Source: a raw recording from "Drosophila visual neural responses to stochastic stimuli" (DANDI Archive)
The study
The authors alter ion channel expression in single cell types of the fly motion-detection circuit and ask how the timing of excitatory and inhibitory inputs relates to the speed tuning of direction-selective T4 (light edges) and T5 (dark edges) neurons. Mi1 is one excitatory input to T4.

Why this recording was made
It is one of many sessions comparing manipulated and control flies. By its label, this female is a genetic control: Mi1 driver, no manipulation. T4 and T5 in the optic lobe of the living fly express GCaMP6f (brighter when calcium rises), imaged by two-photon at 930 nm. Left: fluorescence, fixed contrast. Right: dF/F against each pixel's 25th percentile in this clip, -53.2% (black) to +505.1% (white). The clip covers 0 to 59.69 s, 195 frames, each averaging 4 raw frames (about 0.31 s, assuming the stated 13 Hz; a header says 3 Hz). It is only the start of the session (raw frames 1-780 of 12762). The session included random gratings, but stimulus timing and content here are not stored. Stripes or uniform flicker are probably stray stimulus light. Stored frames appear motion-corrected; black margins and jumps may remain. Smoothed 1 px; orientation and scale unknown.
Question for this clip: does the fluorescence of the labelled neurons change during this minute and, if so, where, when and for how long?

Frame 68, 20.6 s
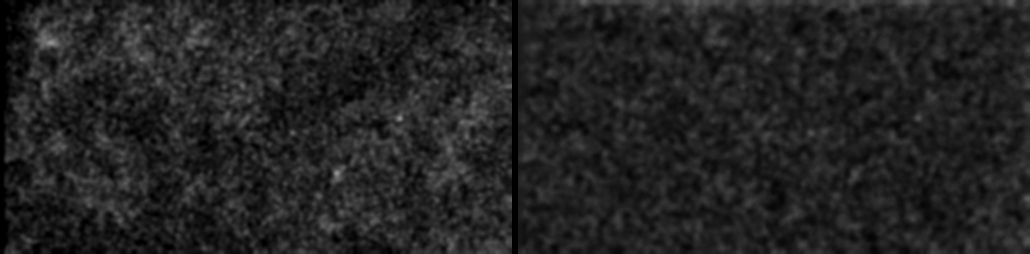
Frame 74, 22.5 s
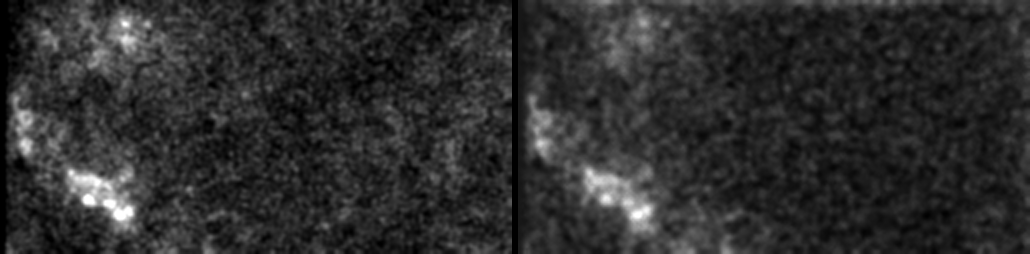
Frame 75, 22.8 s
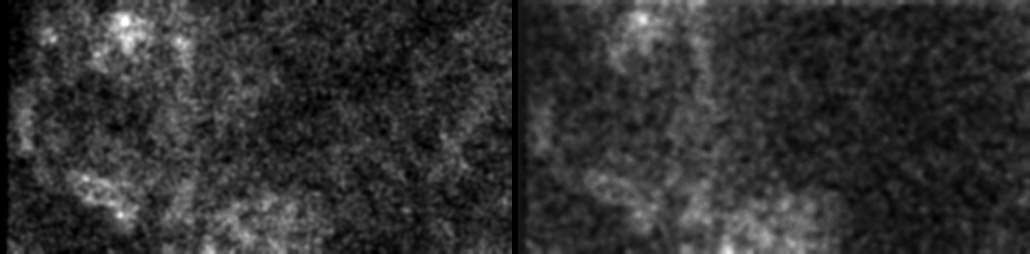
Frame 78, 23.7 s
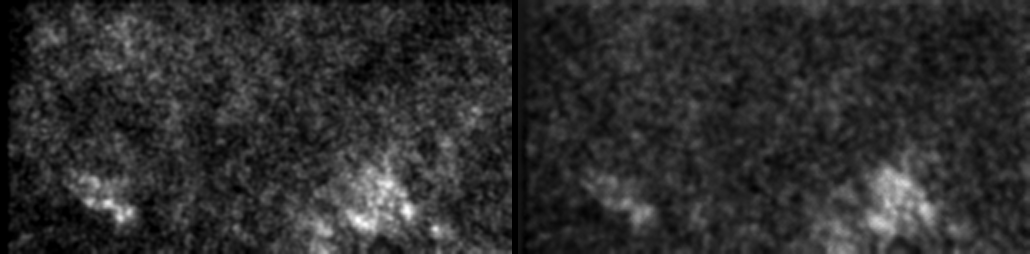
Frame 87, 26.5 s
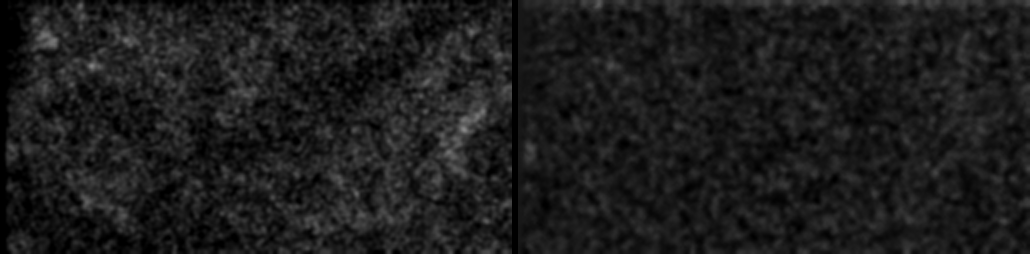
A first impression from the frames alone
Isolated sustained local responses recur at the same point of the stimulus half-cycle, at different sites for each direction of motion. The notes treat these as separate small events and leave spontaneous input open. The fifth episode retraces the first 48.6 s later and direction reverses between pairs, so a half-cycle of about 24.3 s is a reasonable guess. Adding it to the first event (15.4-20.6 s) predicts 39.7-44.9 s, and the second event is seen at about 40.0-44.6 s. Both begin roughly 7 s or more after the bright phase starts, last about 5 s, recruit no neighbours and end shortly before the next sweep. That timing favours stimulus-locked tonic drive, such as a stopped edge or delayed release from inhibition under steady light, over spontaneous activity. Tonic calcium in motion detectors when nothing sweeps is not an obvious expectation. With one event per direction, chance agreement remains possible.

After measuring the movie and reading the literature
Two isolated brief glows between motion sweeps
In one fly's motion-detecting neurons, two tiny spots each glowed once for about five seconds between passing edges; whether the light cycle set their timing cannot be tested in this one-minute clip, and neither spot glowed a second time in this way.

The test that stimulus locking needs, a second glow at the same site one full cycle later, cannot be run: it falls at about 64 s and 89 s and the clip ends at 59.7 s. What follows concerns two events, one at each of two sites, in one fly.

T4 and T5 are motion detectors, expected to respond as edges pass. Here sweeps come about every 12 s; bright and dark phases repeat every 24.3 s and the image pattern every 48.6 s. Between sweeps two small spots glow. After subtracting a local ring, A reaches about 0.7 of resting fluorescence at 15.1-20.6 s and B about 0.65 at 40.0-44.6 s, each more than seven single-frame noise deviations above dark gaps. Both show in the fluorescence panel, with at most 0.3 px drift. A search not given these sites found only these two. Frame averaging and smoothing cannot make a five-second local rise. The first reader's observation stands.

'Recur' does not. At the opposite half-cycle 0 of 2 sites glow. What agrees is an approximate phase, once, across two sites: onsets differ by 24.9 s. A post hoc model gives 16% for slightly tighter agreement, and restricting events to gaps itself forces similar phases.

In other control flies, isolated events of 3 s or more appear in 3 of 4 scored movies, 17 sites in all: 7 in bright gaps and 10 in dark gaps, the bright ones all in the first bright gap. A thin process in rec_15982582 is active in a bright and then a dark gap; a patch in rec_15982407 glows at the start only. Such activity is therefore not confined to bright phases. Of 8 early events, 6 did not return one cycle later.

Several measurements go against my reading. The non-return test is weak: at the same lag even sweep responses returned at only 3 of 8 and 4 of 8 sites in the two flies that supply most of those events, against 7 of 8 in the main clip. A looser count favours bright gaps in those flies. And a patch in rec_15982582 is raised in both bright gaps relative to all dark gaps, so light-linked sustained signal exists.

I favour unlocked local activity, spontaneous or uncontrolled (about 60%, inferred), over stimulus-locked tonic drive (about 28%). Known sustained inputs and disinhibition make the latter plausible but untested. The nearest paper opened, PMC13211874, uses similar edges and reports plateaus in other cells. The source paper could not be opened. A verified small event with an untested cause merits low interest.

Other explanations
1. Stimulus-locked tonic drive under steady light (first reader), about 28%. For: the A/B timing; a patch in rec_15982582 near (52,72) is raised in both bright gaps (251, 194) relative to all three dark gaps (96, 82, 48), so light-linked sustained signal exists in this preparation. Against: A and B do not recur in the second bright phase as that patch does; they start 7-8 s after the bright phase begins; isolated events in other flies occur in dark gaps. Test at +48.6 s in other flies: of 8 early events, 6 did not return and 2 were weakly elevated. This is weak, because the same lag recovered sweep responses at only 3 of 8 sites in rec_15982582 and 4 of 8 in rec_15982407, where 7 of those 8 events lie; it recovered 7 of 8 in the main clip. Drift or run-down there could hide a real return.
2. A late, slow or distant edge reaching the receptive fields, about 8%. For: stimulus content is not stored. Against: no neighbours recruited; A's sweep responses last about 2.2 s at half height, against 5.5 s.
3. Artefact of motion, focus, stray light or display, about 4%. Against: shift at most 0.3 px, ring control, seen in the fluorescence panel. Averaging 4 raw frames and 1 px smoothing act below 0.35 s and a few pixels, so cannot create a 5 s local rise; I used the fluorescence panel, not the percentile baseline. Excerpting 60 s did create the limit of one event per site.
4. Indicator decay after a sweep: rejected, since both sites rise anew from near baseline.

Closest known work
Nearest opened: PMC13211874 (passages). Same: T4/T5 recordings begin with ON and OFF edges in four directions, the probable stimulus class here; it also reports sustained calcium plateaus to steady light in Mi1, C2 and C3. Differs: those plateaus begin at light onset and are in other cells; the passages describe no delayed, isolated T4/T5 events. What is left as new is only the existence of isolated multi-second T4/T5 events between sweeps; their cause is open.
Others, opened as passages:
- PMC8769539: GCaMP6f in T4/T5 terminals with ON/OFF edges; pixels chosen after averaging repeats, which would remove single-trial events.
- PMC8891015: T4 excitation with release from persistent dark glutamatergic inhibition; supports that disinhibition exists, but brief voltage events.
- PMC7069908: review; Mi4, Mi9 and Tm9 are low-pass, so sustained inputs are known.
- PMC6917495: T5 whole-cell; fast depolarization, persistent hyperpolarization, baseline typically stable.
- PMC8371135: Tm9 sustained OFF-flash responses, an input cell.

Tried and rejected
- Fold over all 12762 raw frames: not possible, only 60 s clips available.
- First detector (duration of thresholded components) mixed sweep tails with isolated events; replaced by a gap-rise detector.
- Onset-phase concentration in other flies: R 0.21 for 17 events, 4 of 17 within 1.3 s of phase 15.4 s. Not used as evidence, because gap windows restrict onset phase.
- Same-phase correlation of gap maps in the main movie (bright-bright -0.13, dark pairs -0.15 to -0.17): uninformative, mean removal biases it negative. In rec_15982582 same-phase maps do correlate (0.35 bright, 0.05 to 0.55 dark), which goes against a purely unlocked reading there, though stray light and drift also contribute.
- My earlier reading that non-return in other flies speaks clearly against locking: weakened after the sweep positive control found only 3 of 8 and 4 of 8 returns in those movies.

